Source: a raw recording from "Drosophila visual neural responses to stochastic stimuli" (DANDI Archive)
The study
The authors alter ion channel expression in single cell types of the fruit fly motion-detection circuit and ask how the timing of inputs to the direction-selective T4 (light edges) and T5 (dark edges) cells relates to speed tuning. Mi1 is one of the excitatory inputs to T4.

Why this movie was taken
It is one of many recordings across genotypes, not chosen for what it shows. By its label it is a genetic control: Mi1 driver, no manipulation. A living female's optic lobe is imaged by two-photon (930 nm); T4 and T5 express GCaMP6f, brighter as calcium rises. Left: fluorescence, fixed contrast. Right: dF/F against each pixel's 25th percentile in this clip, -44.6% (black) to +441% (white), dim pixels damped. The session included random gratings; what was shown during this clip, and when, is not stored. Horizontal stripes or uniform flicker are probably stray stimulus light. The clip covers 0 to 59.69 s, the opening part of a longer recording: 195 frames, each averaging 4 raw frames (about 0.31 s, assuming 13 Hz; the series header says 3 Hz, taken as an error). Frames appear already motion-corrected, so black margins or jumps may occur; 1 px smoothing; bleaching uncorrected. Scale not recorded; the view may be rotated or mirrored.

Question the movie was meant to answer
In this control genotype, does calcium in T4 and T5 change during the session, and where and when?

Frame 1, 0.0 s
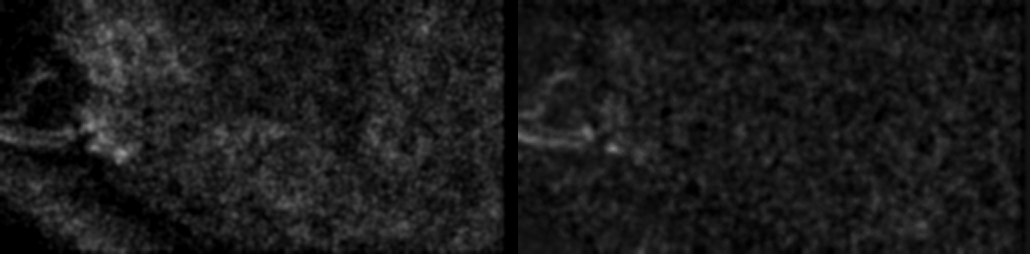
T4 and T5 are the fly's first direction-selective neurons for light and dark edges. T4 collects differently timed inputs, including excitation from Mi1, on dendrites in the medulla's innermost layer, while T5 does the same in the lobula. Both send axons to the lobula plate, where other work shows four layers, each tuned to one direction. Preferred motion depolarizes the cells, calcium enters through voltage-gated channels, and GCaMP6f brightens within a fraction of a second and fades over about a second. Because Mi1 carries its driver but no manipulation here, this animal should show the circuit's normal responses, the reference for asking how input timing sets speed tuning.

At the start, most T4 and T5 processes sit near resting calcium: the broad, dim neuropil is faintly labelled and its dF/F is little above noise. A thin neurite-like strand and a few compact spots where it meets the neuropil are modestly above their own baseline, perhaps axons or terminals with raised calcium. A slight shift of the tissue along such a sharp structure could give the same signal, so one frame cannot decide. Which neuropil is dendritic or axonal is also unclear; brightening and decay over the coming frames would be better evidence of activity.

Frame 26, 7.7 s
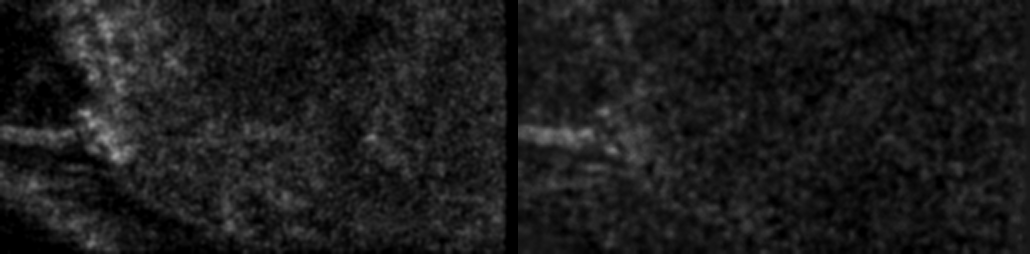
T4 and T5 processes on the far side of the broad neuropil, away from the strand, are active from the first second. A broad patch there rises by 0.6 to 0.9 s and fades by about 2.5 s, perhaps a response to the start of the session. Within it a compact patch then flashes again at 3.7 to 4.0 s and at 5.8 s, to nearly the same height, and each time returns most of the way to baseline within about a second. Repeated rise and decay at one spot, inside neuropil that otherwise barely changes, fits calcium in GCaMP6f better than tissue movement, and a local response fits cells that each view a small part of visual space.

At 5.2 s the border of the neighbouring neuropil also brightens briefly along its length and is down again by 6.5 s. This could be a group of processes active together, or the edge shifting.

The strand is harder to read: it nearly vanishes at 3.7 s, returns, and is broader at 7.7 s, so slight focal movement may add to any calcium change. Most of the population stays near rest after the first seconds, with no tissue-wide response.

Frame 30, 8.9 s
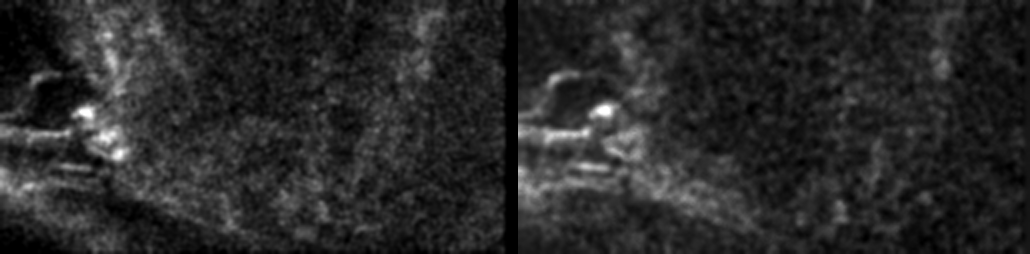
Calcium is rising in several groups of T4 and T5 processes at once, the broadest change so far. After a dim point at 8.0 s, the strand and a short parallel neurite brighten by 8.3 s. The neuropil border beside them then climbs through 8.9 s, and a faint band appears on the far side of the broad neuropil at 8.6 to 8.9 s. Over the same second the unlabelled space outside the tissue begins to brighten slightly, as stray stimulus light would. The visual scene is therefore probably changing, and shared synaptic drive explains such separated rises. The stray light itself is far too weak to account for them, since the neuropil between the groups stays near baseline.

Some of the sharp structures remain ambiguous. By 8.9 s a compact spot where the strand meets the neuropil flares, while a thin curved process, barely visible earlier, outlines a dark space. Calcium filling a dim neurite would reveal it in this way, and the surrounding tissue has not shifted sideways, although a small focal change cannot be excluded.

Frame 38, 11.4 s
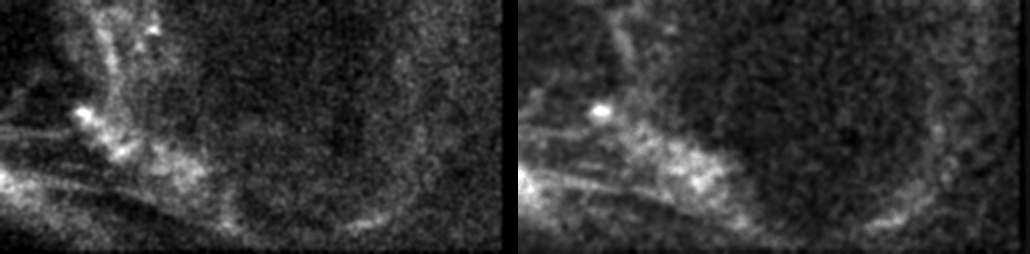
T4 or T5 processes on the far side of the broad neuropil have a real calcium transient. The faint band there flares at 9.2 s, is still raised at 9.8 s and has mostly faded by 10.5 s, a decay of about a second that suits GCaMP6f. Lower on that side, a thin curved strip then brightens from 10.2 s and persists.

The border beside the strand becomes more active too. A row of spots on the other side of the compact spot joins it, and this whole end of the border peaks at 11.1 s. By 11.4 s the strongest signal lies farther along the border, away from the strand. In retinotopic neuropil a moving edge would recruit neighbouring cells in such an order, though one step cannot establish a wave. The unlabelled space outside the tissue keeps brightening from about 10 s, so more stimulus light is reaching the preparation while the border responds; a bright edge entering the display would do both, and would favour T4. The first group dims quickly at 11.4 s, but the tissue has not moved sideways, so withdrawal of drive explains this at least as well as refocusing. The neuropil interior stays near baseline, so the activity remains regional.

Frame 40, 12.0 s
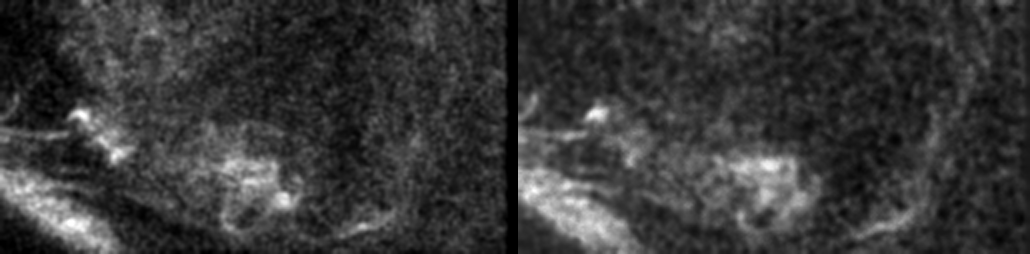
The strongest T4 and T5 signal keeps advancing along the neuropil border, away from the compact spot. From 11.4 to 12.0 s its leading edge moves in two successive steps into tissue that was near baseline, while the stretch behind it dims. A moving edge recruits neighbouring columns in this order, so the continued advance fits the retinotopic idea better than the single step did. The trailing stretch falls by about half every 0.3 s, which lies within the dissociation half-times of roughly 0.14 to 0.7 s implied for GCaMP6-type indicators near room temperature (PMC5138832).

The separate neuropil beyond the dark gap is driven at the same time. Its signal enters at one end by 11.4 s and spreads along the band by 12.0 s in the same sense as the border signal, as expected if two retinotopic neuropils receive the same moving feature.

Tissue movement is a weaker explanation: the resting part of the broad neuropil beside the border keeps its texture to within about a pixel. A looped process around a dark space near the new peak could be a dim arbor filling with calcium, or a small focal change. The curved strip on the far side persists, and most of the interior stays near baseline.

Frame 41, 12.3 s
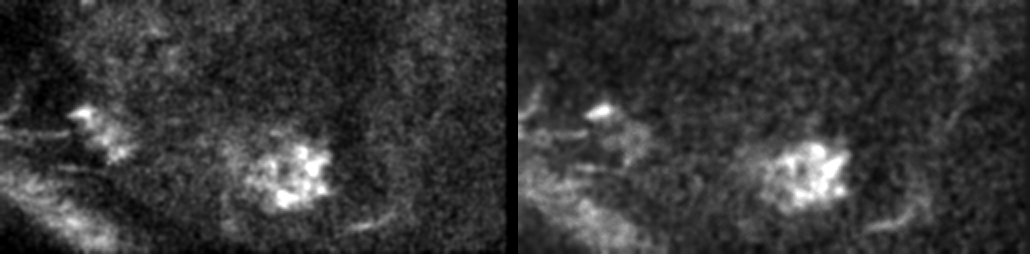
The T4 and T5 signal has advanced a third step along the neuropil border and grown stronger, as a compact cluster of bright spots around small dark gaps. The stretch that was brightest at 12.0 s falls close to its surroundings by 12.3 s. Neighbouring columns are most likely being recruited in turn, and the spots could be closely packed axon terminals or dendritic arbors.

The separate neuropil beyond the dark gap keeps pace. It dims overall, but from its trailing end, while its remaining signal shifts farther along the band, so this is the passage of a response and need not mean that the tissue moved. Parallel advance in two neuropils separated by a silent gap is hard to produce by sliding one oblique layer through focus. The compact spot by the strand and the curved far-side strip stay in place, and resting neuropil nearby keeps its texture, so any movement is small. The looped process that vanished beside the cluster may have been part of an arbor whose calcium has already fallen.

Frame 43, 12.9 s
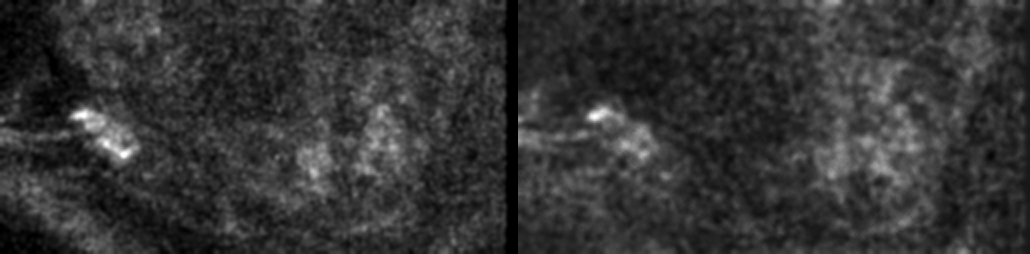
The travelling T4 and T5 signal moves on and weakens as it spreads. The cluster dims from its trailing side first: at 12.6 s mainly its leading part is still bright, with several spots close to where they were, and by 12.9 s little more than a faint patch remains. Neuropil beyond it, near baseline at 12.3 s, now carries a broad, weaker rise. The drive has probably passed to more cells but recruits each less strongly, or less synchronously.

The cluster loses about half its signal every 0.3 s without its site moving, quick but within the range expected for GCaMP6f once drive stops. The separate neuropil beyond the dark gap, which carried its own advancing signal, is back near baseline by 12.9 s, so both responses end together. The light reaching the unlabelled space is still increasing, so the sequence accompanies a brightening scene, which would suit T4. The far-side curved strip also fades.

The group beside the strand stays raised, and its end away from the compact spot brightens. Activity here therefore outlasts the passing response, so the loss is not uniform across the field.

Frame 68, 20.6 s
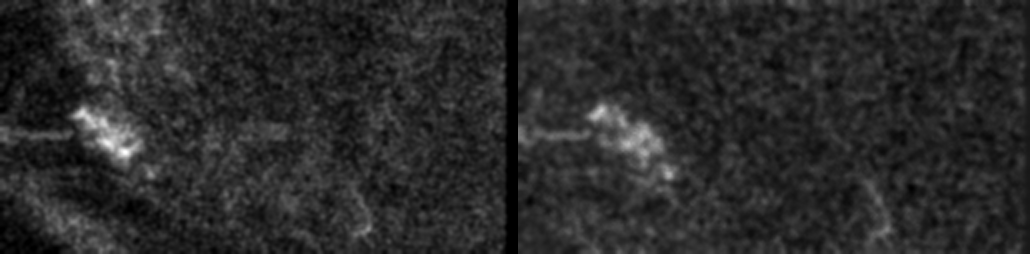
The travelling T4 and T5 response reaches the far margin and ends, leaving sustained signal mainly in the group beside the strand. The broad rise narrows to the far side by 13.2 s and is gone by 14.2 s. Several parallel, fibre-like processes at the far margin then take over, beginning with one streak at 13.2 s, strongest at 14.8 to 15.1 s and near baseline by 16.6 s. They are the next tissue along the path of the earlier steps, so late recruitment by the same moving feature explains their order; the tissue is offset by only one or two pixels.

A thin hooked neurite emerges by 16.6 s, holds its outline and level until about 19 s and dims by 20.6 s, a slow time course that fits calcium in one cell. The separate neuropil has a small pulse at 20.0 to 20.3 s.

The strand-side group stays raised for nearly 8 s with roughly the same outline, so its signal is no single brief transient. The unlabelled space outside the tissue is at a steady bright plateau for much of this time, so the display is probably bright and could provide ongoing drive to some cells. That stray light also lifts the dim neuropil interior by roughly a third, which is not calcium.

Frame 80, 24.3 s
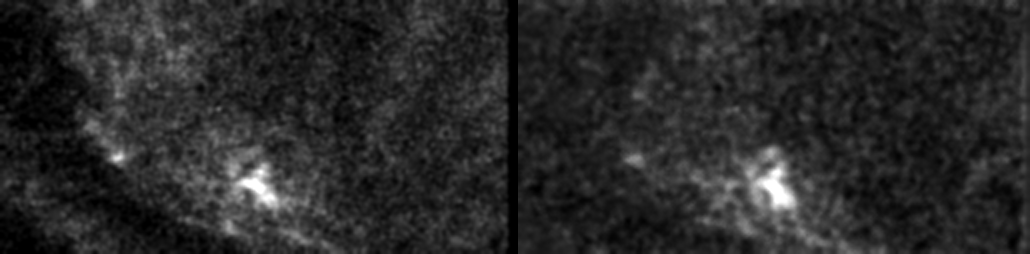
A new wave of T4 or T5 activity starts in the strand-side group and moves along the neuropil border. The group's long-lasting signal, in place since about 9 s, declines from 22.2 to 23.1 s with its outline unchanged, as falling calcium would. It then flares again at 23.4 to 23.7 s. The border next to it brightens at 23.7 s, a patch farther along is the strongest signal at 24.0 s, and by 24.3 s a branched cluster farther still, silent 0.6 s earlier, dominates the field with a weaker halo. The first group has by then shrunk to a small spot. These consecutive steps follow the same border and the same direction as the wave at 11 to 13 s.

The light reaching the unlabelled space has been falling since about 21 s, so the scene is now dimming. In other work T5 cells respond to moving dark edges and T4 cells to bright ones (PMC7069908), so this wave is probably carried by T5, and the earlier one, which came as the light rose, by T4. That is an inference, since both carry the same indicator. The separate neuropil beyond the dark gap stays quiet this time. The resting neuropil is displaced by no more than a pixel or two, and much of the neuropil away from the border stays near baseline.

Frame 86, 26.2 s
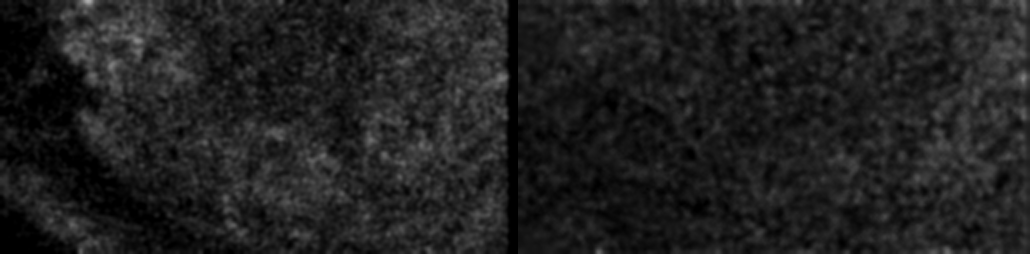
The T4 and T5 signal travels on into neuropil that was near baseline, then disappears. The cluster broadens into a patch of spots by 24.6 s, a branched group peaks at its leading side at 24.9 s, and a smaller group lights up beyond it at 25.2 s. Faint patches farther along follow at 25.5 s, and the region is near baseline by 25.8 s. Successive recruitment of retinotopic columns, each responding briefly to a moving edge, would produce this order. The scene's stray light reaches its low level at about the same time, so a dark edge finishing its sweep, and T5 cells, remain the likeliest cause.

Each stretch fades in place behind the front: the first cluster falls by about half every 0.3 to 0.4 s, and its looped outline lingers weakly until about 25.8 s, as GCaMP6f signal might. The strand-side spot stays in place through 25.2 s and resting neuropil keeps its position, which argues against a sideways slide. The brightest branches change shape within 0.3 s, as they would if different cells take turns. Fibre-like processes appear briefly at the far margin, as they did after the earlier travelling cluster, so a stimulus edge has probably crossed the same columns twice in the same direction.

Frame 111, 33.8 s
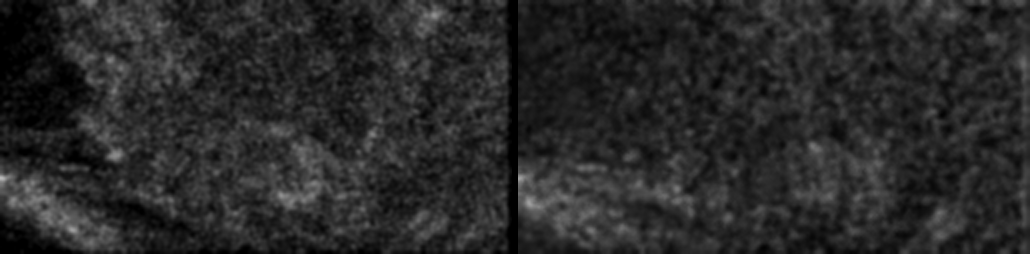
T4 and T5 activity shifts from a few fine processes on the far side of the broad neuropil to the separate neuropil beyond the dark gap. A slender far-side process brightens from about 27.1 s and is joined by an elongated neighbour by 28.0 s. The neighbour is gone by about 29.2 s, while the first process peaks near 29 s and remains as a small branched structure at 30.2 s before both sites are near baseline at 31.4 s. Such separate time courses at fixed places fit different cells driven at different moments.

The separate neuropil then rises in place from 31.4 to 33.5 s, a gradual recruitment that suits calcium under sustained drive. An oblique process at the far margin brightens at the same time, peaks at 33.2 s and fades by 34 s. By 33.8 s the separate neuropil is less concentrated but reaches farther along the band, while a patch within the broad neuropil, weak at 32.6 s, enlarges into an arch. The light reaching the unlabelled space is still low, so these rises are not stray light; near-simultaneous rises in distant places suggest that a new stimulus is beginning.

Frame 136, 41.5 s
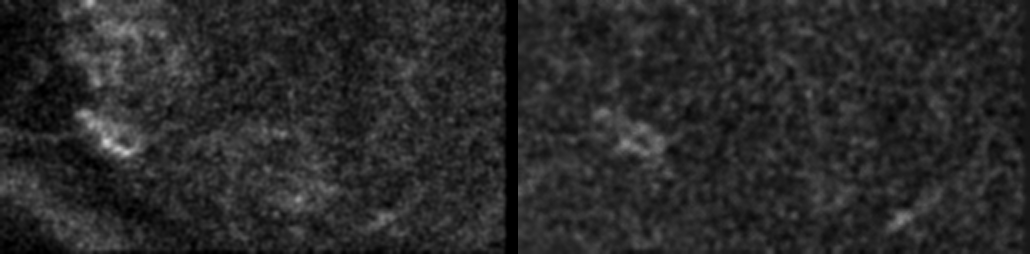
A wave of T4 and T5 activity crosses the neuropil again, but in the opposite direction to the two earlier ones. It fills the far half of the broad neuropil at 34.5 to 34.8 s, with spots inside it, two converging flanks and a thin curved process at 35.1 s. It passes through the interior at 35.4 to 35.7 s and reaches the strand-side border at 36.3 s. The signal at 35.1 s is therefore handed on, not simply lost. Light in the unlabelled space rises from about 34.5 s, so a bright edge moving the other way is the probable cause, and T4 the likelier carrier.

The separate neuropil dims from 33.8 to 35.1 s and then recovers. Its new signal appears first at the end it reached last at 12 s and spreads back, which is also a reversed order, and it peaks at 36.9 s. Resting structures stay within about two pixels, so movement does not explain the reversal.

The strand-side group then holds its signal in place until 41.5 s, weakening somewhat, while the light stays at its bright plateau, as it did after the first brightening. A compact patch near the former arch peaks at 39.4 s, is dimmer in place at 40.3 s and nearly gone by 41.5 s, a course that favours a local calcium transient.

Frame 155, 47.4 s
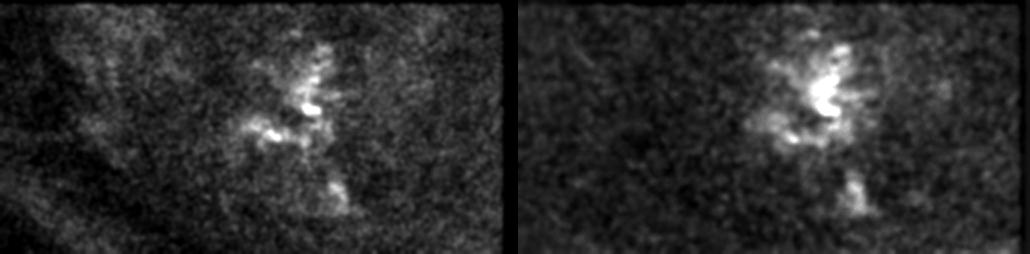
T4 and T5 fall quiet across the field, then a new wave of activity enters from the far side. The strand-side group and a short far-side process weaken over about 3 s in place, and by 45.5 s the whole population is near baseline. Because the group keeps a recognizable outline at its resting fluorescence, this slow loss fits calcium falling as drive wanes.

A diffuse far-side patch rises weakly at 46.5 s and is strong by 46.8 s. By 47.1 s the strongest signal has moved inward to a cluster that was silent 0.3 s earlier. By 47.4 s this is an intensely bright branched group with finer side processes and a separate spot beyond it, while the far-side patch is already fading. The signal is thus advancing toward the strand side, and strong drive to a few columns could fill their arbors this fast.

The light in the unlabelled space is just starting to fall, which accounts for the slight dimming of tissue elsewhere and suggests a dark edge acting on T5. A motion-correction margin shows that the tissue shifted, but resting neuropil nearby keeps its texture to within about a pixel, far less than the distance the signal has travelled.

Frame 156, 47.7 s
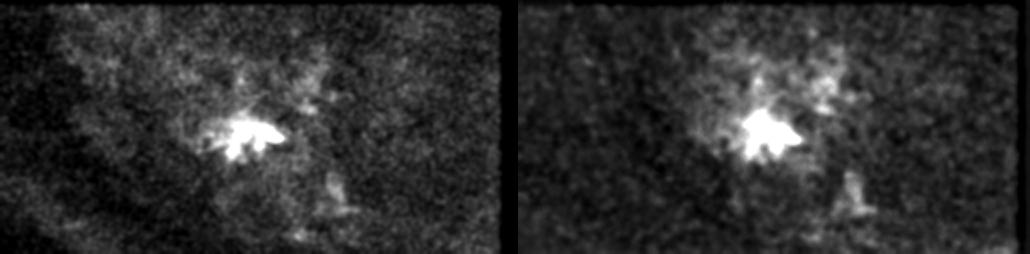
The strongest T4 or T5 signal passes from the first cluster to an adjoining group, which was already weakly raised at 47.4 s. Within 0.3 s that group becomes an intense, compact mass with several short, finger-like processes, exceeding the top of the dF/F scale. Strong drive to the next few columns could fill their arbors or terminals with calcium this quickly. It lies on the strand side of the first cluster, so it continues the inward advance that began on the far side, as a moving edge recruiting neighbours would.

The first cluster dims by about 40% but leaves weaker spots where its brightest parts had been, and the separate spot beyond it stays in place. This decay in place favours calcium and argues against a sideways slide, and its speed is within what GCaMP6f allows. The new group's form differs from the thin band there before, which could mean that more arbors have filled; a small focal shift cannot be excluded. The neuropil away from these groups stays near baseline.

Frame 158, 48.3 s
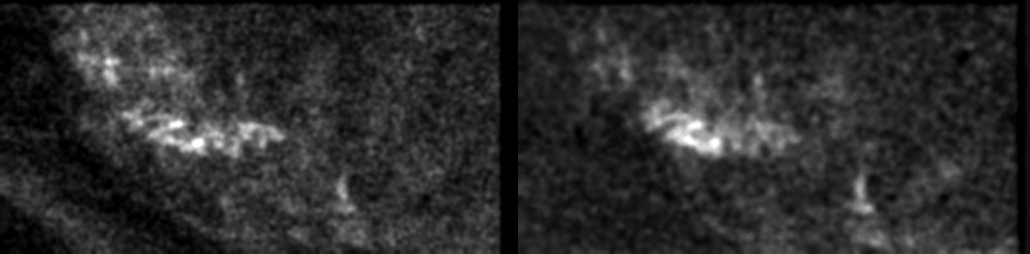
T4 or T5 activity is passing along a row of neighbouring processes. The compact mass opens into a comb-like band of bright spots by 48.0 s, with new signal on the side away from the first cluster. By 48.3 s the strongest dF/F lies in that newly recruited half, and a weaker patch has appeared farther along. With the earlier handovers this makes a steady progression in one direction since 46.8 s, as expected if a moving edge crosses the receptive fields of adjacent columns. The repeated spots may be terminals or arbors of separate columns, though their identity is not labelled.

This band runs opposite to the border waves at 11 to 13 and 24 to 25 s, and it lies in a neighbouring strip on the inner side of the one they used. In other work the lobula plate has adjacent layers tuned to opposite directions (PMC5582866), and such an arrangement would explain both differences.

The trailing half dims but keeps its tip in place, and a small process beside it also fades in place, as falling calcium would. The tissue is displaced by about three pixels at 48.0 s, much less than the advance, so movement may blur the band but does not create it.

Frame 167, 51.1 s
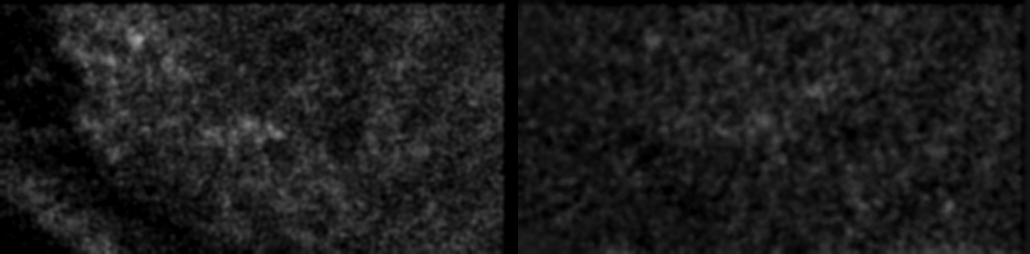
T4 or T5 activity takes one more step in the same direction, then collapses to near baseline. At 48.6 s a small group of spots beyond the band is at its brightest while the comb-like band fades with its outline largely preserved; both have lost most of their signal by 49.2 s. The fade in place suits GCaMP6f after brief drive, and this further step strengthens the case for a moving edge crossing neighbouring columns. The strand-side group at the neuropil's edge then rises weakly, peaking near 49.5 s, and may be the last site reached.

The light in the unlabelled space falls throughout and is back at its low level by about 50 s. As at 24 s, a travelling response has accompanied a dimming scene, which points to T5 and a dark edge. The tissue was displaced at 48.0 s but lies within about a pixel of its resting position by 48.6 s, so movement contributes little to the flare or its loss.

From 49.8 to 50.5 s, processes around the band's trailing end carry a weak, diffuse rise that subsides by 51.1 s, perhaps a small calcium response. A thin process near the dark gap appears only briefly.

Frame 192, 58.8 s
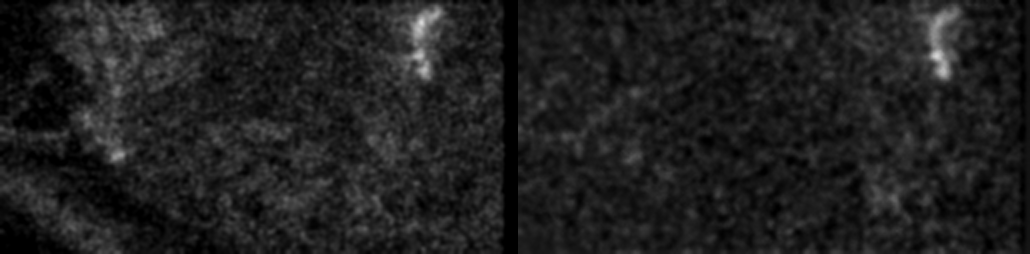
T4 and T5 rest for about 5 s, then a few processes on the far side of the broad neuropil are driven strongly. From 52.3 to 56.3 s the whole population stays near baseline, so the earlier travelling bursts leave no lasting activity, as expected if drive ends between stimuli. The unlabelled space is also at its darkest, so little stimulus light is reaching the preparation. At 57.5 s a diffuse patch inside the neuropil and a weaker one on its far side rise together. The interior patch is gone by 58.5 s. Meanwhile a slender, beaded process at the far-side patch brightens at 57.8 s and is intensely bright from 58.2 to 58.8 s. Calcium filling one cell's neurite, or a few terminals in a row, would explain this narrow shape, with surrounding neuropil near rest.

The frame is displaced at 57.5 s, but the residual shift of resting structures is about a pixel, and the slender process holds its place and brightness for at least 0.6 s. Its place, the far side, is also where the previous two waves began. A stimulus restarting there would explain that better than a process drifting into focus. Whether it decays in place is not yet visible.

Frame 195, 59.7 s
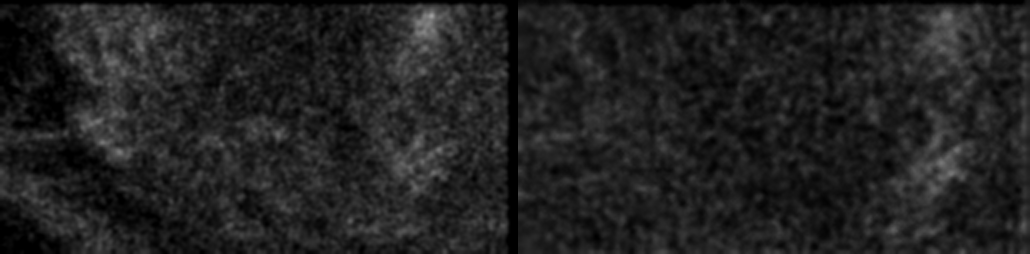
The strongly driven far-side T4 or T5 process begins to lose its calcium, while processes farther along the same side start a weaker rise. The slender process blurs and broadens at 59.1 s but stays in place, dims from its inner end by 59.4 s and has lost about half its signal by 59.7 s. This is decay in place, at a speed that suits GCaMP6f after drive is withdrawn. The strand stays recognizable throughout, and so does the compact border spot until it weakens at 59.7 s, so calcium is a better explanation than a bright process passing through focus.

A thin process beyond it rises from 59.1 s, and by 59.7 s a patch of oblique fibres is the strongest signal. The light in the unlabelled space is beginning to increase again, so a bright edge reaching neighbouring columns from the far side, as at 34 s, could do this. The fibres change shape and a motion-correction margin appears, but the residual shift is only about a pixel. The clip ends before this patch's decay, or any advance across the neuropil, can be seen.

